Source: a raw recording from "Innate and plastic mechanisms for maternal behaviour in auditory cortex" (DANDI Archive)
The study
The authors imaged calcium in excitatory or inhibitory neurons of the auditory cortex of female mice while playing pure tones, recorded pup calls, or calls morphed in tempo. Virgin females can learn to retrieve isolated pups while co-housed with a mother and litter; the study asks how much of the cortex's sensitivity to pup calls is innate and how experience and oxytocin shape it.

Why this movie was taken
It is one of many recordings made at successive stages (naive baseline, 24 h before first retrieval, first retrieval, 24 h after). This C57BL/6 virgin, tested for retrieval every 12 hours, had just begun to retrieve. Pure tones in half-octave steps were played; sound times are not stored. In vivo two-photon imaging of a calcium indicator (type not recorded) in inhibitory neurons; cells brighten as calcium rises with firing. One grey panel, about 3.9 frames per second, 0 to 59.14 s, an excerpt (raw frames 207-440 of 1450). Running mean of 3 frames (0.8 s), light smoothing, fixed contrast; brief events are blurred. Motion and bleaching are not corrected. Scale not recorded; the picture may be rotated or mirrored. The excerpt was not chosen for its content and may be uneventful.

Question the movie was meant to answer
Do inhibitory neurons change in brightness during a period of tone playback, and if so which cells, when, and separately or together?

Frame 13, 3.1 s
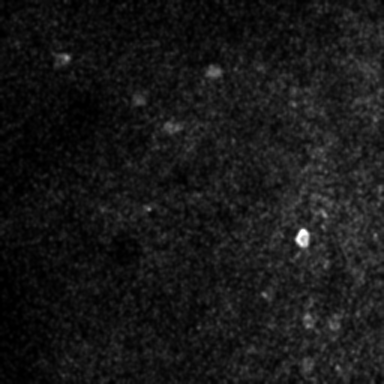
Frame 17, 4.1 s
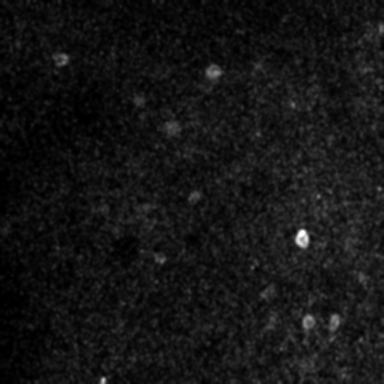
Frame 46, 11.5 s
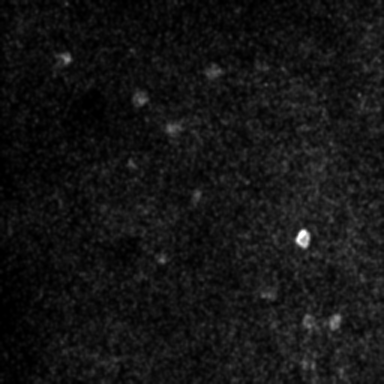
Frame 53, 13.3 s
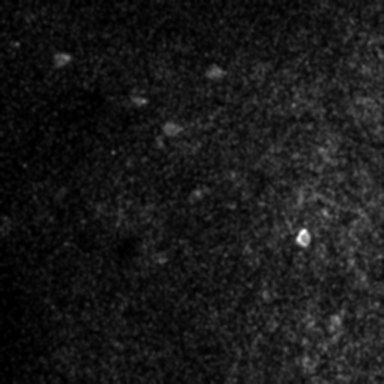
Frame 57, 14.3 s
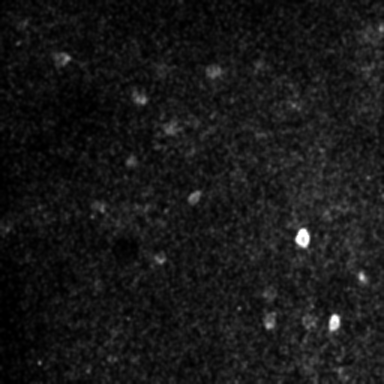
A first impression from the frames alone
Field-wide neuropil calcium follows slots about 5.1 s apart, but only some slots give a large response. Frames: large neuropil rises peak near 3.3, 13.6, 34.3 and 49.4 s, and another starts at about 59 s. The intervals are close to multiples of 5.1 s. Slots in between (about 8.7, 18.6, 23.5 and 43.5 s) show only small rises, and those near 39 and 54 s show almost none. Earlier analysis found the same period and phase in other pure-tone recordings, but not in this mouse's pup-call recording. Inference: the neuropil probably reports a fixed tone schedule, and slot size may reflect tone frequency, so the pooled interneuron processes could carry a tuning curve without stored sound times. Sound-evoked movement could give the same rhythm.

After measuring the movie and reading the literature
Interneuron neuropil flashes on a hidden tone clock
In three of three mice hearing pure tones, the haze of fine processes around inhibitory neurons tends to brighten at moments falling on every 20th raw camera frame, with 18 of 35 such moments giving a clear flash; whether strong and weak flashes mark different tone frequencies is suggested but not proven.

Auditory interneurons send dense fine processes through the tissue, and their summed fluorescence forms a haze between the cell bodies. Here the haze brightens abruptly over most of the field, most strongly toward the right border. With cell bodies masked, the large brightenings reported by the first reader are real. Of five complete large ones, four are steepest on exact multiples of 20 raw frames, 5.12 s. The fifth, at 28.2 s, was missed: it comes five frames before its slot and lasts twice as long. Neuropil also rises without the clock.

Other movies show what the clock is. Two more tone recordings, from other mice and other parts of the session, rise at the same phase counted from the start of recording. In three of three, phase 0 gives the largest mean jump, the phases agree (p=0.010), and 18 of 35 slots exceed the 95th percentile of off-grid times. NV41 is weak. Two pup-call recordings show no lock, but injected responses of half size were missed there too, so they are a poor negative control. A tone schedule started with the camera is the simple explanation, inferred because sound times are not stored. Extra averaging does not create or remove the lock.

Why only some slots respond is less certain. Size should recur when the tone list repeats. Scanning lengths of 4 to 11 slots, 9 stood out over the three mice (corrected p=0.010). Restricted to fully measured slots, agreement between mice remains (34 of 45 pairs; p=0.007, corrected 0.051), but within movies it does not reach significance (5 of 8 pairs; p=0.11). Dropping one movie leaves p=0.017-0.064, and the score is also high during response decay. Spatial patterns support nine in two of three mice. Tuning is therefore a lead. The full 1450 frames would decide it.

A second idea failed. In this mouse the on-grid events involve few cell bodies (0-3 of 28 regions), but in NV25 they involve 14-29 of 73.

Movement could follow the same tone list, as reported for visual cortex (PMC9905016). In-plane shifts do not explain slot size here; rises in NV25 correlate weakly with speed (r=0.30), and neither body nor focus movement was recorded.

The source paper could not be read, and the record gives no schedule. The nearest opened paper, PMC7269667, already shows that neuropil can alter apparent frequency tuning; others subtract it. What is left is an interneuron case in three recordings and a way to recover missing tone times. The clock is well supported, the tuning only suggested.

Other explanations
1. Sound-evoked movement or arousal, graded by sound, as main source: about 15% (a route by which A could act). FOR: small sound-specific movements explain sound-evoked visual cortex activity (PMC9905016). AGAINST: no relation to in-plane shift in NV47; in NV25 rises correlate weakly with speed (r=0.30) and the slot-shift test gave no value. No body video.
2. Focus motion: about 5%. FOR: some somata dim at 34.3 s; in NV25, 7 of 73 cell regions fall by over 2 noise units at raw 1160. AGAINST: fine processes appear and somata do not change together.
3. Slot size set by state, adaptation or preceding activity, not frequency: about 30%. FOR: slot 320 follows the off-grid event and has no step; within-movie 9-slot repetition is not significant. AGAINST: between-mouse agreement at 9.
4. Light leak or periodic hardware fault: about 3%. AGAINST: graded across the field, variable in size, fast rise then decay; but the darkest 5% of the field also follows the haze (r=0.64, about 3-11 raw units), and absence in call movies is weak evidence.
5. Spontaneous rhythm: under 3%; it would not hold a frame-count phase in 3 of 3 animals.

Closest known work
Nearest: PMC7269667 (opened in part): two-photon tone responses in ferret and mouse auditory cortex, where neuropil contamination can change a cell's best frequency and add apparent tonotopy. Same: neuropil carries frequency information. Differs: tone times known, not interneuron-only, neuropil treated as a contaminant. Left as new: only that, in 3 interneuron recordings, the neuropil reveals unstored tone timing, with a tentative 9-step order.
PMC10345144 (opened in part): interneuron subtypes and principal neurons of mouse auditory cortex with sound; neuropil removed (FISSA).
PMC7331716 and PMC11383378 (opened in part): tone imaging in mouse auditory cortex; ring neuropil subtracted at 0.9 and 0.7.
PMC9905016 (opened in part): sound-evoked, movement-linked activity in visual cortex; supports the movement rival.
PMC9249896, PMC5614559, PMC6834370 (opened): no match for 'neuropil'.
PMC8387235 (opened in part): related paper citing the source; electrophysiology tones at 0.5-1 Hz, not this schedule.
PMC4460767 (abstract only): VIP cell responses in auditory cortex.

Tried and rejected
In-plane movement as cause of slot size in NV47 (no relation). Averaging as cause of the grid. Cycle lengths 4-8, 10, 11 (no support). 'Neuropil without somata': in NV47 the four large on-grid events recruit 0-3 of 28 cell regions and the off-grid one 6 of 28 (11 of 28 with the first window), but in NV25 the five large on-grid events recruit 14-29 of 73 and off-grid ones 1-9, so it does not repeat. Call movies as a firm negative control: injection shows too little power. 'All large rises are on the grid': 4 of 5. Assigning actual frequencies: not possible.

